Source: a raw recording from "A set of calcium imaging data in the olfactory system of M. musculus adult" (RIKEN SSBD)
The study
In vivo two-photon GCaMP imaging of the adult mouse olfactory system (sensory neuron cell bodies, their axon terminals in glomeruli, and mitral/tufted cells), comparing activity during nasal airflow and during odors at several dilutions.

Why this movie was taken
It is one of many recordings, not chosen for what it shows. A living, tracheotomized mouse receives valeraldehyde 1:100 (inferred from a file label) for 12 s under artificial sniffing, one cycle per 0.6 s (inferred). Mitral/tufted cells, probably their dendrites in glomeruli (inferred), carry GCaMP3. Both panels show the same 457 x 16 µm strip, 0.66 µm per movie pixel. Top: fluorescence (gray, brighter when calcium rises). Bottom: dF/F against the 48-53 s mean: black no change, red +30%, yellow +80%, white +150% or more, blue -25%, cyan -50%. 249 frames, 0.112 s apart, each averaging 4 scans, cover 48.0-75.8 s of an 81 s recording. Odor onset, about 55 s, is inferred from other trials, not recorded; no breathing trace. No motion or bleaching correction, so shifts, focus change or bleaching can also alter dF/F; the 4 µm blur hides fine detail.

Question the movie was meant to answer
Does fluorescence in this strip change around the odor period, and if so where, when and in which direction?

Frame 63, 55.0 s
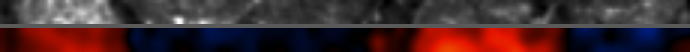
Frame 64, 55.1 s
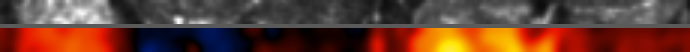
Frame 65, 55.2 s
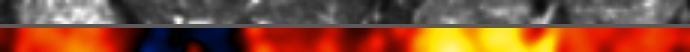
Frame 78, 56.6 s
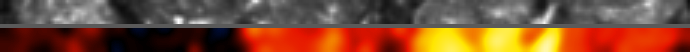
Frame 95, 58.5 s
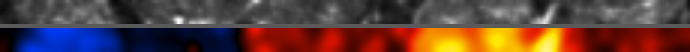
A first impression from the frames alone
One glomerulus reverses from fast excitation to deep suppression within about 3 s while its neighbours stay excited. Seen: the tufts start to rise at 55.0 s in the same frame as the strongest zone, crest near 44% above baseline at 55.7 s, lose height with each sniff, are below baseline by about 58 s and settle 35-40% below. Delayed local inhibition could do this, and so could sensory adaptation. Another possibility (inference) is a very sensitive receptor whose axons fire briefly and then fail by depolarization block at this high odor concentration. That would explain early excitation, later silence and slow recovery without lateral inhibition. Known from other work: suppressed mitral/tufted calcium usually accompanies reduced glutamate input (PMC8059884). The final summary says three further trials repeat the direction.

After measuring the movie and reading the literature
One smell relay lights up, then falls silent
When a strong odor arrives, one smell-processing cluster in the mouse brain is among the first to respond, then within about three seconds drops below its resting level and almost stops following the sniffs until two to three seconds after the odor ends, while its responding neighbours stay active; why it falls silent was not tested.

What could not be tested comes first: no blanks, weaker doses, sensory-terminal or glutamate imaging, or drugs were available. The cause of the reversal is therefore inferred.

The reversal itself is seen in 4 of 4 trials, in one glomerulus, one field and one dose. In the main trial it brightens at about 55 s, peaks near 55.7 s, crosses its resting level at about 57.6 s and settles near -40% on the movie's own scale. Responding neighbours C, D and E stay above rest until the odor ends; B has no clear odor response. Shifts stay under half a pixel, B stays sharp, and the glomerulus recovers, so motion, focus and bleaching do not explain it. Frame averaging cannot create a change lasting seconds, though it limits onset order to one frame.

Three details were added. The glomerulus leads C and E by one frame in 4 of 4 trials, but ties with D or follows it. Its sniff peak advances by 55-72 degrees, about 0.1 s, similar to D and opposite to E; a trend-only null does not produce this. After odor, imaged neighbours change within about half a second, while this glomerulus starts to recover 2-3 s later.

Two arguments did not survive checking. Sniff modulation fades to near noise in 3 of 4 trials, but it tracks brightness with r 0.98-1.00, so it is not separate evidence for silenced input; the indicator may also be insensitive at low calcium. And trial 15, which looked like the strongest D response with the weakest suppression, has an ordinary D rise in absolute units, so it says nothing against inhibition from D.

The nearest paper opened is PMC11633753: the most sensitive glomerulus at high dose responds briefly, falls below baseline and returns late, also in sensory terminals and with GABA-B and D2 blockers, modelled as depolarization block. PMC8059884 reports biphasic glutamate input, and PMC11908152 favours inhibition. Input failure in a sensitive receptor is my leading account at about 50%, since the same pattern has been traced to the terminals elsewhere. Against it: sensitivity was not measured, the overshoot is absent by 75.8 s, and D also falls below rest after odor. Inhibition and ordinary adaptation remain open.

So this is a clear, repeatable case of a known kind, for another odor. The possible addition is the phase advance before the fall, but the likely source paper concerns phase and could not be read. Decisive test: the same glomerulus at weaker doses, with terminals imaged. Sustained responses at low dose and terminals falling with the tufts at 1:100 would support input failure; terminals staying high would refute it.

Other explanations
1. Delayed bulbar inhibition, intra- or interglomerular, about 25%. For: preprint PMC11908152 explains non-monotonic mitral/tufted glomeruli by inhibition; B rises at odor offset. Against: A stays low 2-3 s after imaged neighbours fall. Unimaged glomeruli and slow inhibition are not excluded, and no trial comparison here counts against it.
2. Sensory adaptation or transmitter depletion, about 20%. For: smooth fall (tau 2.2-3.6 s), modulation scaling with level, and D's low level after odor. Against: below-rest level during odor needs resting activity to use the same adapted pathway, which is possible.
3. Direct odor inhibition of the same receptor after excitation, about 3%. Untested.
4. Focus, motion, bleaching or display, under 2%: opposite signs in one strip, stable B, recovery, 4 of 4 trials.

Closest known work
Nearest: PMC11633753 (Conway 2024, passages opened). Same: mouse mitral/tufted glomerular calcium; a strong ester odor turns a sustained response in the sensitive glomerulus into a brief one falling below baseline, with delayed return; also in terminals. Differs: ethyl tiglate and hexyl acetate, dose series, rebound above baseline; of six further odors tested one gave it. Left as new here: another odor, and a sniff-phase advance before the fall, which the passages read do not mention.
PMC8059884 (passages opened). Same: biphasic (3.5% of pairs) and dose-dependent adapting glutamate input; suppression matched in input and output. Differs: other odors, 4-s exposure.
PMC11908152 (passages opened). Same: mitral/tufted glomeruli losing response at high dose, more in sensitive ones. Differs: awake, explained by inhibition.
PMC13116878 (passages opened): resting glomerular activity partly driven by airflow.
PMC4585128 (abstract only): habituation reflects reduced peripheral input.

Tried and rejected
Motion, focus, bleaching, clipping, duplicates: do not explain A. About 1% of D's pixels clip to black after odor, so D's loss of rhythm there is less certain. Phase shift from falling trend: null at most 1 degree in A; from frequency mismatch: fitted frequencies reduce but do not remove it. Dropped from my draft: rhythm loss as separate evidence, and trial 15 as evidence against inhibition from D. Processing: averaging 4 scans per 0.112 s frame leaves about 5 frames per sniff, so it cannot make a multi-second reversal but limits onset order to one frame. The single 16-µm-high strip shows only part of each glomerulus and hides possible inhibitory sources; the 48-75.8 s excerpt ends before a late rebound could be seen. The 4-µm blur cannot make opposite signs 80 px wide.

